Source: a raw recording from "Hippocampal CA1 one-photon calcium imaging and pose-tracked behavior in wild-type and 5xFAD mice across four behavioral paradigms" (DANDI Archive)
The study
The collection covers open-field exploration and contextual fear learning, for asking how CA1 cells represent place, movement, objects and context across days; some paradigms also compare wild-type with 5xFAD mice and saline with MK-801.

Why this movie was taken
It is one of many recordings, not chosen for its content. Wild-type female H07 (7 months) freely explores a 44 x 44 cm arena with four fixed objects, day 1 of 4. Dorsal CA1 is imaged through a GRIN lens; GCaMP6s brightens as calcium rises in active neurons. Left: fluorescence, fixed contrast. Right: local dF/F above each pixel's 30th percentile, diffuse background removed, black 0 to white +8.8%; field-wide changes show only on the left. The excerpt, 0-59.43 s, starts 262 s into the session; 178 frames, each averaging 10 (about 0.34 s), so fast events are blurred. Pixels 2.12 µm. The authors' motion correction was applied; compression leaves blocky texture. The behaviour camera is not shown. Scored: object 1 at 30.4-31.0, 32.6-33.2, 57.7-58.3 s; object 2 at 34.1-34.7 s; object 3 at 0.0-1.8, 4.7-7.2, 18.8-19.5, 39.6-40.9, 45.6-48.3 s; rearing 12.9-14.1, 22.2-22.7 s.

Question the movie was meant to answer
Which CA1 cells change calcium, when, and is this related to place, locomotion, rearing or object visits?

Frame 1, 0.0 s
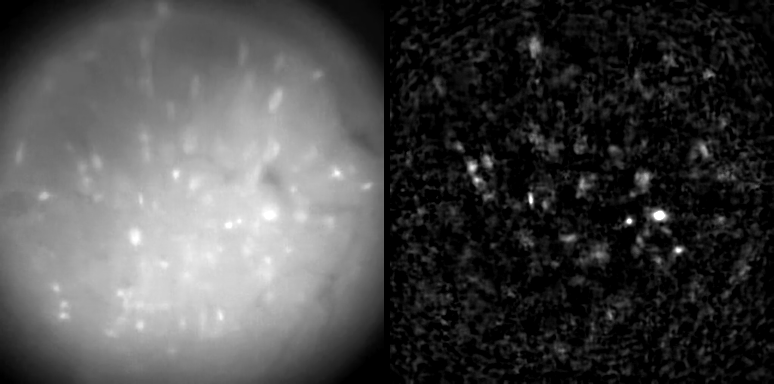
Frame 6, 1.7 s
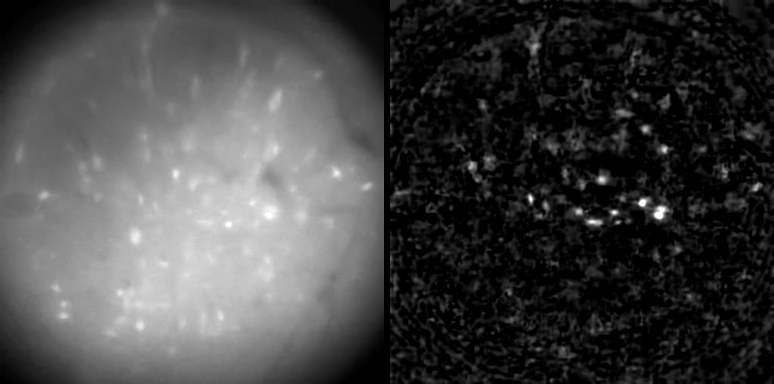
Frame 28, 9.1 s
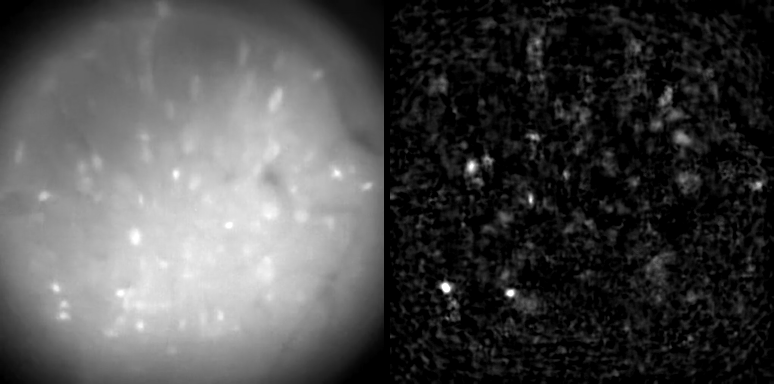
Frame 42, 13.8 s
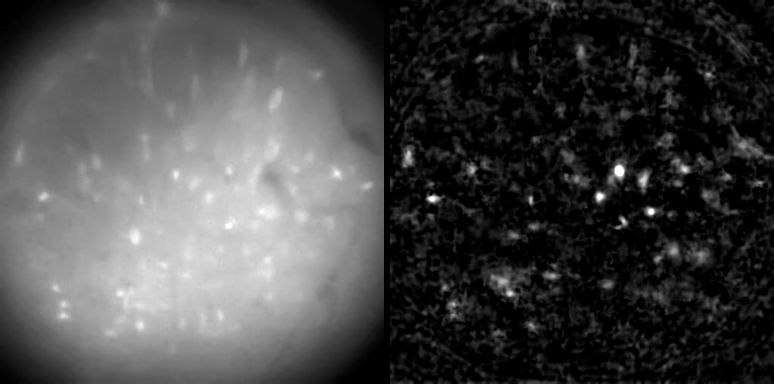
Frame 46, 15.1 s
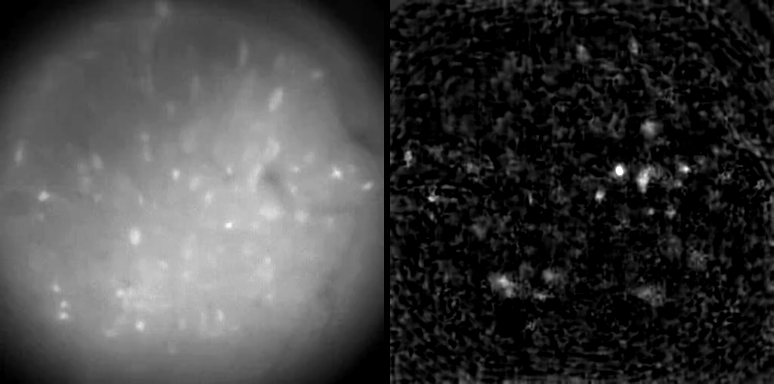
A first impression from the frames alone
The population pattern of the first object 3 contact is rebuilt before a later one, including weak and diffuse elements. The bright soma and its two small neighbours at 0.0 s return in the same arrangement at 18.5-18.8 s. The notes report this trio, but the sheets suggest the match is wider: the narrow soma, the profile along the shadow and a dim broad patch are also raised at both times. The trio begins about 3 s before scored contact in the second case. The two small cells precede the large soma there, and they are already fading while it stays high in the first, so a similar order is possible. The pattern is not rebuilt at the 4.7, 39.6 or 45.6 s visits. Inference: it may represent one approach side or route to object 3. It could also be slow drift in the active population, since both good matches fall in the first 20 s and the late visits do not match.

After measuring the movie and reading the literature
Four CA1 sources co-activate twice near object 3
Three small neurons and one blurry patch in a mouse's hippocampus lit up together around two of five visits to the same object, but the rest of the picture did not repeat better there than at a moment with no visit, so object, place, route and chance cannot be told apart.

First, what could not be tested or failed. Position and heading on each visit are not supplied, so approach side is untested. The test for object 3 specificity came out against the idea (p 0.26). Across movies, same-object visits were more alike than different-object visits in 1 of 2 testable movies.

What is seen is narrower than reported. At the first contact a large soma, two small neighbours and a dim broad patch are lit. All four are near baseline at 9-15 s and lit again at 17.7-19.7 s, at the same pixels. In this clip they are jointly high only then: 2 of 5 object 3 visits. The other two named elements, the narrow soma and the profile beside the vascular shadow, are raised at both times but were already active in between.

In the second episode the small cells rise at 16.0 and 16.4 s, and the large soma and broad patch at 17.7 s, before scored contact at 18.8 s. Contact therefore did not start them. The same order cannot be shown for the first episode: it began before the excerpt, the large soma is clipped, and a second source lights beside it.

The wider pattern is not supported. Without the six elements, 2 of 17 active sources are shared with the 18.8 s visit, against 7 of 17 with the 39.6 s visit and 7 of 17 with a moment near 37 s with no visit. Image correlation keeps a weak residue (92nd to 97th percentile). Recurrences like this occur at about the chance rate over the movie; frame 1 is at the 96.5-98th percentile, but starting from the second episode gives 36-91.

Simple drift does not explain the four: visits 2 and 3 are closer in time than 1 and 3 but less alike, although removing brightness and trend shrinks the visit 1-3 likeness from 0.16 to 0.05. On day 2 the large soma fires beside an object 4 visit without its two partners.

Could the processing have made it? The percentile baseline and rectification did not, since the left panel shows the same re-onset. Ten-frame averaging limits timing to about 0.3 s. One-photon projection may merge cells, and the broad patch may be out-of-focus light. The one-minute excerpt makes two good matches look special. Axial tilt is untested.

The likeliest account, by inference, is unreliable place- or path-related activity in a few cells, with chance close behind. Nearest print is PMC10842170, where place discharge varies between crossings and coactivity recurs modestly; only this instance is new. The part of the record read does not report it.

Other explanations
(1) Chance coincidence picked by eye, about 33%. FOR: recurrence across the movie is at the chance rate (2-6% of frames above the 95% null), and starting from frames 56-58 it is unremarkable; visit specificity p 0.26; a non-visit moment at 37 s shares more of the remaining ROIs, 7 vs 2 of 17. AGAINST: frame 1 is at the 96.5-98th percentile; no same-lag block exceeds the full-image correlation before regression (1 does after).
(2) Approach side or route code for object 3, about 7%. FOR: rise before contact. AGAINST: 2 of 5 visits only; inconsistent across movies; day 2 dissociation. Direction unmeasured.
(3) Slow drift or persistence as the whole cause, about 3%. AGAINST: four elements are off in between; visits 2 and 3 are closer in time than 1 and 3 but less alike (-0.03 vs 0.16). FOR: fits the narrow soma and profile; visit 1-3 similarity drops to 0.05, and 1-2 to 0.02, after removing brightness and trend.
(4) Motion, focus or processing artefact, about 2%. Re-onset also appears in the left panel; shifts <=0.1 px. Axial tilt is untested.

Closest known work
Nearest: PMC10842170 (passages opened): CA1 place discharge is highly variable between crossings and 1-s coactivity recurs modestly. Same: partial recurrence of a co-active group in mouse CA1 imaging. Differs: no object visits. Left as new: only this one instance.
PMC8775446 (passages opened): visit-by-visit selectivity of CA1 cells in free exploration; average field formed at the 7th attendance. Differs: circular track, single cells, no scored objects.
PMC5321734 (passages opened): fields slightly before or within landmarks. Differs: head-fixed treadmill, electrodes.
PMC12040320 (passages opened): directionally tuned fields on a rat maze. Differs: rat, corridors.
PMC10651862 (abstract only): CA1 fields anchored to a moving object during homing. Differs: task.

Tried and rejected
First ROI centres and masks were 10-20 px off from a crop-scale error; discarded and replaced by checks. The family-wise shuffle in a check is invalid (circular seam in the tested corner) and its block p of 0 used a negative-mean null; neither is used. Ordered repetition of the trajectory: forward and reverse diagonals equal (0.059 vs 0.053). The next stretch matches too (3.0 with 20.0 s, r 0.38), which hints at a shared path but is untestable without position. The wider-pattern claim and the object 3 specificity claim failed their tests in a check.

